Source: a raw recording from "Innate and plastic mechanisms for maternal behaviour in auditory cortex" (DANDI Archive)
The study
The authors image calcium in excitatory or inhibitory neurons of the auditory cortex of female mice while playing pure tones, recorded pup distress calls, or calls morphed to be faster or slower. They ask how much of the cortex's sensitivity to pup calls is innate, and how experience with pups and oxytocin shape it.

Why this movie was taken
It is one of many raw recordings, made so that cell responses can be compared before co-housing, at first retrieval and 24 h later. This C57BL/6 virgin female was co-housed with a mother and litter, tested for retrieval every 12 h, and imaged here when she had just begun to retrieve pups. Prototypical calls (most common interval between syllables; session label 71b, j6a, 61f) were played; sound times are not stored. One grey panel, in vivo two-photon: a calcium indicator (type not recorded) in inhibitory neurons, brighter as calcium rises with firing. Excerpt of raw frames 812-1045 of 1220, 3.9 frames/s, 58.62 s; running mean of 5 frames (1.3 s) and slight smoothing, so brief events are blurred. Fixed contrast; no motion or bleaching correction; fine flicker is photon noise. Scale not recorded; the picture may be rotated or mirrored. The clip was not chosen for content and may be uneventful.

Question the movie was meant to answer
Do inhibitory neurons in auditory cortex change in calcium signal while prototypical pup calls are played, and if so which cells and when?

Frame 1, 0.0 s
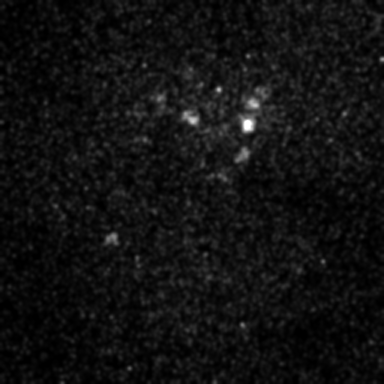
Inhibitory neurons of the auditory cortex, the sparse GABA-releasing minority, are being watched in a living mouse that has just begun to retrieve pups. Sound reaches them through thalamic and local excitatory inputs. When they spike, voltage-gated channels admit calcium, which the indicator reports, and the GABA they release limits and times the firing of excitatory neighbours. Work in other mice suggests that maternal experience and oxytocin reshape this inhibition, so that cortical responses to pup calls become stronger and more reliable. The experiment asks which of these cells change their calcium when prototypical calls play.

At the start, only a handful of cells stand out from the dim neuropil. The brightest soma sits in a short chain with a moderately bright neighbour on one side and a dimmer, elongated one on the other; a two-lobed cell, or two touching cells, lies across from it, and another cell sits well apart. A faint ring beside the chain is probably a soma whose nucleus excludes indicator. The brightest cell may be firing now, but high indicator expression, good focus or a high resting calcium level would look the same in one frame. Silent or weakly labelled interneurons may be hidden in the dark areas, so this frame sets a baseline only.

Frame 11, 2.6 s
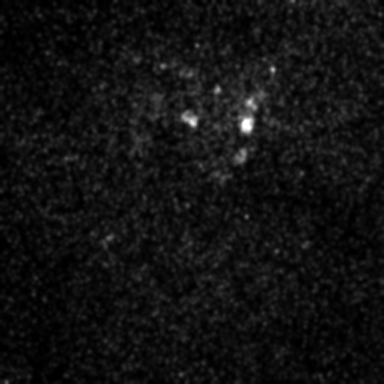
The isolated interneuron holds its signal for about 1.2 s and then loses more than half of it by about 2 s, fading from a clear soma to a faint streak, while the two-lobed cell holds roughly its level. A one-cell decline at this pace would fit calcium being pumped out and buffered after earlier firing, as indicator signals usually fall over a second or so once spiking slows.

Tissue movement competes with that reading. Around 1.0-1.5 s several structures change together: a thin process, probably a dendrite or axon, seen beside the brightest cell at 0.5-0.8 s is lost, the ring-like soma weakens, and the brightest cell's neighbour drops by about a third before largely recovering by 2.6 s. Breathing or a small body movement may have shifted the focal plane for a moment, which could also carry the isolated cell partly out of focus, although that cell does not recover with the others.

No labelled soma shows a clear calcium rise, so nothing here looks like a call-evoked response. The brightest cell's core is at the top of the display range, so its apparent steadiness cannot distinguish high expression from sustained or even changing calcium.

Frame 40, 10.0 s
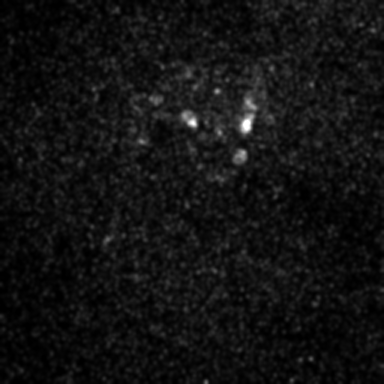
The labelled interneuron somata stay near their resting calcium levels for most of the next 7 s, but one small structure makes a brief rise. Beyond the two-lobed cell, on the far side from the isolated cell, haze gathers into a spot from about 6 s, reaches roughly two and a half times its earlier signal near 8 s and is falling by 9.2 s. A small soma or dendrite that spiked and then cleared its calcium would follow this course. The tissue slides very little at the time, but the chain's elongated cell dips near 7.7 s, so a brief focal shift cannot be excluded.

The two-lobed cell is dimmer around 3.8-5.1 s and sharp again by 10.0 s, a change too small to count as firing. The brightest cell looks constant, but its core is at the display limit, so this says little about its calcium.

The elongated cell now appears rounder, with a slightly darker middle. An indicator-poor nucleus would give this, but photon noise can reshape so dim a soma equally well. The isolated cell stays faint and flickers, almost vanishing at 7.4 s, so its earlier fade was not a clean, continuing decay. If calls played here, they evoked no shared response.

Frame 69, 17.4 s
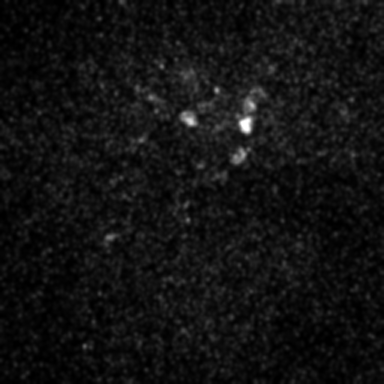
A dim interneuron, probably a weakly labelled soma, brightens briefly in the dark gap between the two-lobed cell and the brightest cell. It gathers into a small spotted ring from about 13.0 s, nearly doubles by 13.6 s and is almost back to its starting haze by 15.1 s. A short burst of spikes followed by calcium clearance would suit that pace, and in another recording of this mouse the same structure flares more strongly while its neighbours stay steady. Here the case is less clean: the tissue slides slightly at 13.1 s, and the soma below the chain and a diffuse patch on the two-lobed cell's outer side also brighten a little, so movement may contribute.

The isolated cell is almost lost at 12.5 s, returns as a thin streak at 13.8 s and is clearest as a small oval at 16.1 s. Renewed firing could produce this, but it only regains a modest level, so its return mainly shows that the early fade was not a permanent loss.

The chain's elongated cell brightens for about a second near 12.0 s, a small change close to the noise. The brightest cell's core is at the display limit, so a calcium rise there could be hidden. The main somata do not rise together as shared sound-driven input might cause.

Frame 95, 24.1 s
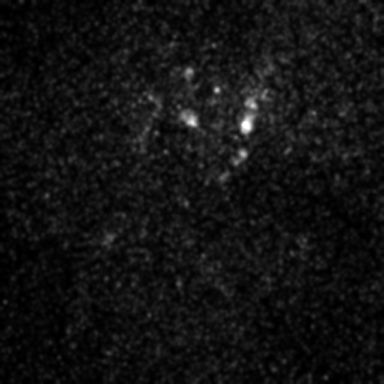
A small structure beyond the two-lobed cell, the one that gathered near 8 s, takes on signal again. Its haze begins to brighten by 22.8 s, stands out as a compact spot at 23.0-23.3 s and persists at 24.1 s. A small soma or dendrite might be firing there for a second time. The two-lobed cell looks narrower and somewhat dimmer at 21.8-23.3 s, and by 24.1 s a faint curved process, probably a dendrite, emerges beside it, so a small focal shift could also bring the spot into view. The tissue itself slides only slightly. A rise that decays while neighbouring cells keep their level would favour firing.

The chain's elongated cell forms a clear ring at 18.4-19.7 s and again at 23.0 s, consistent with an indicator-poor nucleus inside labelled cytoplasm, and is about a quarter brighter near 22 s. At 24.1 s it becomes a narrow pair of spots; photon noise can alter so dim an outline, so this need not mean a new slice.

A faint structure at the end of the chain, past the brightest cell's neighbour, also creeps upward from about 21 s. The isolated cell stays weak, and the brightest cell's core remains at the display limit. Nothing suggests shared, call-driven recruitment.

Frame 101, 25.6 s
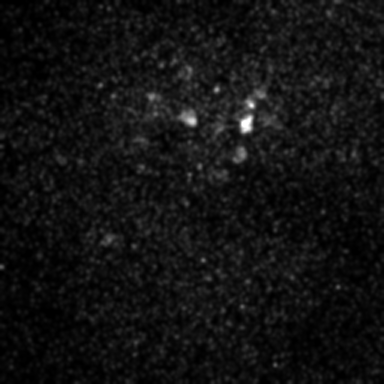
The small structure beyond the two-lobed cell, the last candidate for activity, begins to lose its signal. Its bright core fades over about 1.5 s to a faint, partly hollow outline, a pace that suits calcium clearance after spiking. The larger neighbours stay nearly in place and near their usual levels, which leaves firing open, though this dim structure is too weak to rule out a small change of focus.

Several other outlines change at the same time: the curved process breaks up, leaving a small spot near one end, the elongated chain cell turns from two spots into a hollow oval by 24.8-25.1 s, and the small isolated point dims. Changes of this size in dim structures are expected from photon noise over a 1.3 s average, so they are weak evidence for tissue movement and none for firing.

The brightest cell's saturated core becomes slightly broader from about 25.1 s; a small calcium rise could do this, but the change is within noise. The faint structure at the end of the chain keeps the modest gain it made earlier. The two-lobed cell persists. No response to calls can be identified.

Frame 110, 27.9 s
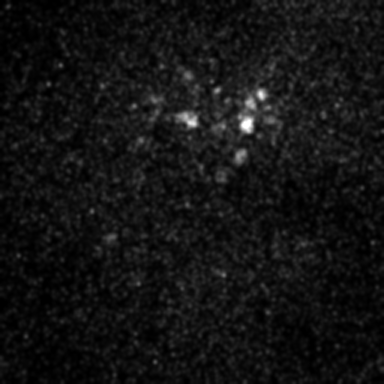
A small labelled structure at the end of the chain, just past the brightest cell's moderately bright neighbour, is probably taking in calcium as it fires. It grows from a faint haze at 25.6 s to a small, partly hollow outline by 26.1-26.4 s, then to a compact bright spot at 27.4-27.9 s, doubling its signal in little over 2 s to about three times its level earlier in the clip. Repeated spiking in a small soma or dendrite could build calcium this way, and the averaging would stretch even an abrupt onset over about a second.

Movement is a weaker rival. The tissue slides by less than a tenth of a soma's width, the elongated and two-lobed cells change far less, and the adjoining neighbour dims only briefly near 26.1 s before brightening alongside this structure rather than trading signal with it. The two-lobed cell's patchy outline from 27.6 s and the changing outlines of other dim structures are within what photon noise produces. A purely local change of depth cannot be excluded from one plane.

No comparable rise appears in the other cells, so the event looks like one cell's activity; shared recruitment by a call is not evident.

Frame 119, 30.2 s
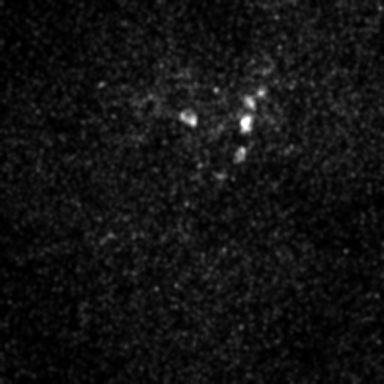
The structure at the end of the chain stays highly active-looking, with its signal wavering rather than simply decaying. It dips at 28.4-28.7 s, climbs to a new high at 28.9-29.2 s, more than three times its early level, and then loses over a third by 30.2 s. Renewed spiking on top of partial calcium clearance would produce this pattern.

Its neighbour argues against a simple exchange of signal through refocusing: it is at one of its brightest levels at 28.4-29.2 s, while this structure is also bright, and is again bright at 30.2 s when the structure has dimmed. The tissue moves by less than a tenth of a soma's width throughout. Firing is therefore the better reading, though a small local shift in depth could add to the changes.

The two-lobed cell falls back to its usual level and becomes a compact, slightly hollow soma. The faint ring below the chain flattens to a short bar from 29.2 s, the spot beyond the two-lobed cell fades, and the isolated cell thins to a streak; these small changes in dim structures could be noise. The brightest cell's core stays saturated. No shared rise suggests recruitment by a call.

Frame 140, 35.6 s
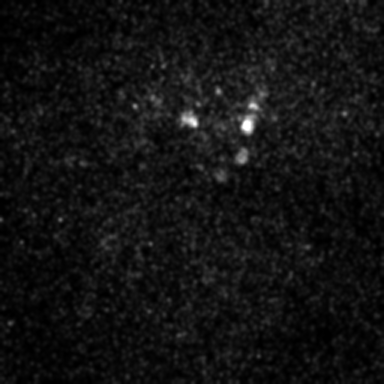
The structure at the end of the chain makes its strongest rise and then shuts off, the clearest calcium-like transient so far. From its partial dip at 30.2 s it builds to a bright, compact spot by 31.5 s, peaks at 32.3 s at about four times its level early in the clip, loses nearly half of that by 33.3 s and is only haze by 34.6-35.1 s. Renewed spiking followed by calcium clearance fits this course, including the fall over about 2 s.

Movement does not explain it well. The tissue shifts by less than a tenth of a soma's width during the rise, and the larger cells stay near their usual levels. The adjoining neighbour weakens at 31.5-32.0 s but recovers by 32.5 s while this structure is still near its peak, so the two do not simply trade signal. In another recording of this mouse the same structure also rises and falls, which supports activity in a small soma or dendrite. A local change of depth remains possible.

The tissue slides only after the signal has collapsed, with the chain and two-lobed cell slightly displaced by 35.6 s. The isolated cell fades after 32.8 s. The brightest cell is saturated and the two-lobed cell shows no matching transient, so call-driven recruitment of a group is not evident.

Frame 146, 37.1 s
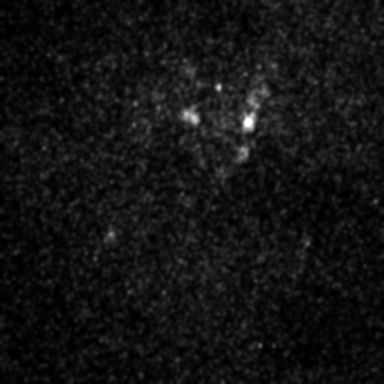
The structure at the end of the chain makes a third, smaller rise just as the tissue begins to move. It returns from haze to a modest spot by 36.1-36.6 s, at less than half its earlier peak, then dims and blurs together with its neighbour by 37.1 s. Another short burst of spikes would fit after the two stronger rises. This one is less certain, because the brightest cell, the two-lobed cell, the elongated cell and the small isolated point all drift together by about a quarter of a soma's width between 35.6 and 37.1 s, which firing cannot cause, and the neighbour itself loses about a fifth of its signal. A change of depth along with the drift is likely.

The elongated cell loses signal on one side and the ring-like soma below it fades to haze, as such movement or noise could cause.

A thin process briefly links the two-lobed cell to the isolated point at 36.3-36.6 s. It is probably a dendrite or axon grazing the focal plane, so the point may belong to that cell; the point sharpens as the link fades. The isolated cell gathers from haze into a compact spot from 36.3 s. A small calcium rise is possible, but refocusing during the drift is at least as likely.

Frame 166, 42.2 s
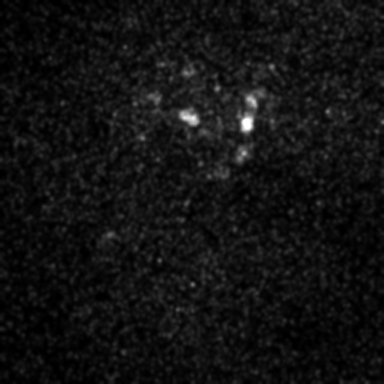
The interneurons are carried by the largest tissue movement of the clip so far, and some probably leave and re-enter focus with it. The drift continues to about 37.9 s, holds until about 41 s and has mostly reversed by 42.2 s. The brightest cell's neighbour is weakest at 37.9 s, a third below its usual level, and regains full brightness as the tissue returns. The isolated cell and the small isolated point are brightest near 37.6-38.1 s, and the point then fades to a faint spot by 40-42 s. Such linked changes fit a shift of depth better than separate firing in each cell.

The structure at the end of the chain drops back to a weak extension by about 39 s and stays there, so its series of rises has ended.

The two-lobed cell gives the new candidate for activity: it is somewhat dim at 40 s and then brightens by about a third by 42.2 s. A calcium rise is possible, but the faint spot beyond it reappears and the tissue is moving back at the same time. The isolated cell makes a second, smaller rise near 41 s and ends faint. The brightest cell's core remains saturated, and no call-driven recruitment is evident.

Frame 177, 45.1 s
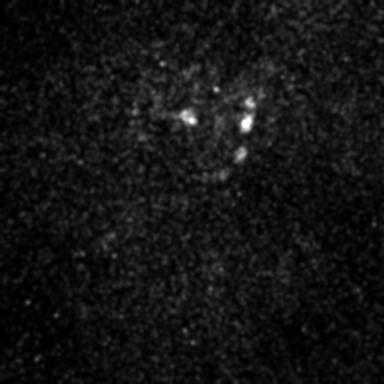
The two-lobed interneuron stays brighter than earlier in the clip, dipping slightly around 43-44 s and climbing again by 45.1 s. Continued or renewed calcium entry would fit, and its gain since 40 s is not simply lost. Its outline changes meanwhile: a darker middle inside a bright rim appears at 43.3-43.5 s, then it fills in unevenly and shows a short extension away from the chain from 44.0 s, perhaps the base of a dendrite. An indicator-poor nucleus would give the dark middle, but photon noise alone can hollow or fill a soma this bright, so the shape says little about depth.

Between this cell and the brightest one, a faint ring emerges at 43.3 s, is clearest at 44.0-44.5 s and blurs by 45.1 s. It lies where a dim structure flared near 13.6 s, so it is probably the same weakly labelled soma. Its total signal barely changes now, so it gives no evidence of firing. The spots beyond the two-lobed cell fade meanwhile.

The chain's elongated cell becomes smoother and then about a third brighter by 45.1 s, and the small isolated point sharpens from 43.3 s. Modest calcium rises are possible, but a small focal change could lift both, and no shared call response is evident.

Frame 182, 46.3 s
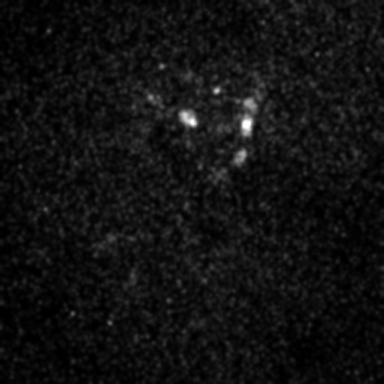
The two-lobed interneuron reaches its highest signal so far, which makes it a candidate for a calcium rise. It is about a tenth brighter at 45.3-45.8 s than at 45.1 s, roughly a third above its typical level and a fifth above where it stood near 44 s, and begins to fall by 46.3 s. A run of spikes could build calcium at this pace. A small focal change is a real rival: the elongated cell and the soma below the chain are also slightly high at 45.1-45.6 s, and the cells all drift slightly the same way by 46.3 s. The two-lobed cell's rise is the larger, so firing is plausible but unproven.

The elongated cell then loses some of its gain, the soma below the chain fades to haze after 45.6 s, and the brightest cell's neighbour spreads by 46.1-46.3 s. A diffuse structure on the two-lobed cell's side away from the chain gathers into a spot from 45.8 s; this is a different structure from the compact spot that brightened near 8 and 23 s. Its gain is small, so noise or refocusing would explain it.

The two-lobed cell's short extension disappears, as expected for a thin dendrite leaving focus or lost in noise. The brightest cell's core is saturated, so a rise there would stay hidden.

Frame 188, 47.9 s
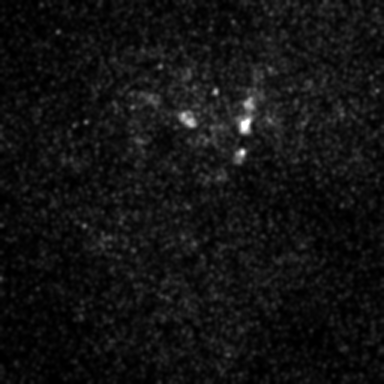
The two-lobed interneuron's signal falls by about a fifth over 1.6 s, back near its usual level. Following its high at 45.6 s, this decline has the pace of calcium being cleared after spiking, so a modest transient in this cell is plausible. It also opens into a patchy rim around a darker middle by 47.4-47.9 s; a slice nearer its indicator-poor nucleus could dim and hollow it together, though photon noise can give such a rim without any change of depth. The tissue has drifted slightly, so refocusing remains a rival.

The chain's elongated cell changes differently: from 47.1 s, its end nearest the brightest cell becomes a compact bright spot while the other end stays dim. Somatic spiking would usually raise calcium through the whole soma, and the cell's total signal hardly changes, so noise or a slightly different slice fits better than firing. The brightest cell's neighbour stays near its usual level.

The diffuse structure on the two-lobed cell's outer side spreads back into haze. A thin process, probably a dendrite or axon, shows briefly at 46.6-46.8 s where the compact spot beyond the two-lobed cell brightened earlier. The isolated cell, compact until 47.1 s, fades to haze. No call-driven recruitment is evident.

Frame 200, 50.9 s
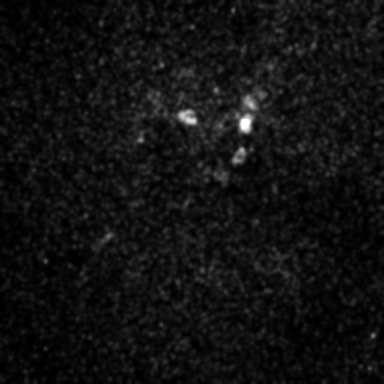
A small spot on the far side of the two-lobed cell from the chain is the strongest candidate for activity now. It builds from faint haze to its highest level of the clip near 50.2 s and is already falling by 50.9 s. A small soma or dendrite taking in calcium could do this, but the spot is dim and only moderately above the noise, so a brief refocusing is also possible.

The two-lobed cell brightens again by about a quarter to 49.1 s, dips and is partly recovered by 50.9 s. Renewed spiking could cause this, though its neighbours and the soma below the chain are also slightly high. By 50.4 s it is a bright rim around a darker middle, so its two lobes are more likely parts of one soma's cytoplasm than two touching cells.

The chain's elongated cell loses its bright end by 48.4 s and opens into a ring by 49.9-50.9 s, so its one-ended gain at 47.9 s did not become a transient; an indicator-poor nucleus fits, although noise can hollow such a dim soma. The isolated cell turns from haze into a streak, but its total signal stays within its usual flicker. The brightest cell's core is saturated, hiding any modest rise. No shared call response is evident.

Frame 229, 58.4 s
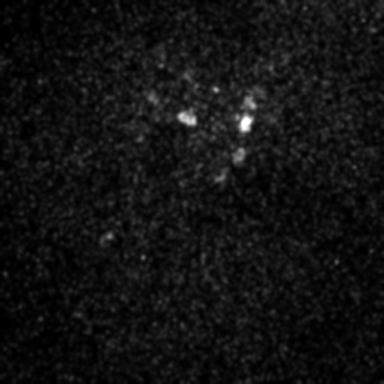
The interneurons finish the clip without another clear calcium transient. The isolated cell's streak shrinks to a weak spot by 52.2 s, stays faint and variable to 57.1 s and returns as a small oval at 58.4 s, all within its usual flicker.

The two-lobed cell dips near 52.2-52.5 s, recovers by 53.5 s, dips again near 55 s and looks fuller at 58.4 s. It nonetheless stays about a third brighter than in the first seconds; slowly rising calcium or a gradual change of focus would look the same. The chain's elongated cell loses its clear ring and ends somewhat dimmer. The soma below the chain almost vanishes near 52.5 s and returns brighter than usual by 54.3 s, a swing that refocusing or weak firing could cause. The diffuse structure on the two-lobed cell's side away from the chain briefly forms a faint ring at 52.2 s, so it may be another weakly labelled soma.

The structure at the end of the chain stays low after its rises at 27-33 s, which remain the clip's most convincing sign of activity. Across the clip, no group of cells rises and decays together as call-driven recruitment might cause. Saturation in the brightest cell and missing sound times mean a response cannot be excluded.

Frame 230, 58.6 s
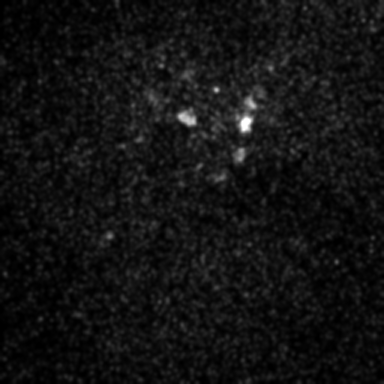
The interneurons do not visibly change their calcium state in this last quarter second. The brightest cell keeps its saturated core, so a change there could not show, and the two-lobed cell, the chain's elongated cell and the small isolated point hold roughly their level and place. The averaged frames share most of their raw data, so only a large, abrupt calcium influx would show over so short a step, and none does.

The isolated cell shrinks from a small oval to a weaker spot, and the soma below the chain becomes slightly more diffuse. Both changes are within their earlier flicker, so neither counts as firing or calcium clearance. The isolated cell's return at 58.4 s therefore gains no support as the start of a transient. The clip ends with no identifiable response to the calls.

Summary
Inhibitory interneurons of the auditory cortex receive sound through thalamic and local excitatory inputs. Their spikes admit calcium, which the indicator reports, and release GABA that limits and times the firing of neighbours. Most labelled somata here show only small changes over 58.6 s. The exception is a small structure at the end of the chain, which climbs from about 25 s, peaks near 28.9 s and again at 32.3 s at about four times its early level, collapses by 34.6 s and makes a weaker rise at 36.3-36.6 s. The tissue barely slides during the two main rises and the neighbours change far less, so firing is the likeliest cause.

Weaker candidates are a dim soma near 13.6 s, a spot beyond the two-lobed cell near 8 and 23.6 s, the two-lobed cell near 45.6 s and a spot on its far side near 50.2 s. The isolated cell loses over half its signal between about 1.2 and 2 s.

The largest tissue movement, about a quarter of a soma's width, comes at 35.6-42 s and probably explains the dimming of the brightest cell's neighbour then. Much of the apparent hollowing and filling of dim somata is no more than photon noise would give.

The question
Only partly answered. One labelled inhibitory structure, at the end of the chain, probably changes its calcium, mainly at 26-34 s, and a few others may change more weakly. Whether pup calls caused any of this cannot be told, because sound times are missing. No group of cells rises and decays together.

This is not evidence that the other cells ignore calls. Averaging over 1.3 s blurs brief events, the brightest cell's core is saturated in every frame, few cells are visible, and a single plane cannot fully exclude local changes of depth. Motion-corrected traces aligned to the calls and averaged across repeats are needed.

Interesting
1. The chain-end structure peaks at 28.9, 32.3 and about 36.5 s, roughly 3.5-4 s apart. It is smaller than the neighbouring somata, so it may be a small soma, a soma cut near its edge or a dendrite. In another recording of this mouse it also rises and falls, near 18 and 40 s. Confidence that it is active is moderate; that it follows sound is a guess. Sound times, a calcium-insensitive second label or fast volume imaging would test both.

2. The brightest cell stays high while its neighbours are dimmer, and shows no evident hollow nucleus. It may fire tonically, have high resting calcium or overexpress indicator; in mouse cortex, GCaMP that fills the nucleus goes with weaker sensory responses (PMC9699699). Because its core is saturated, neither its steadiness nor its filled nucleus is certain. Raw intensities, a z-stack and targeted electrical recording would help.

3. Most visible somata lie close together, and weakly labelled ones surface from dark areas. The dim one between the two-lobed and brightest cells nearly doubles at 13.6 s and flares about threefold in another recording of this mouse, so nearly invisible cells may be among the responsive ones. Confidence is moderate. Whether the clustering is real is unknown; a z-stack followed by staining for parvalbumin, somatostatin and VIP would test it.

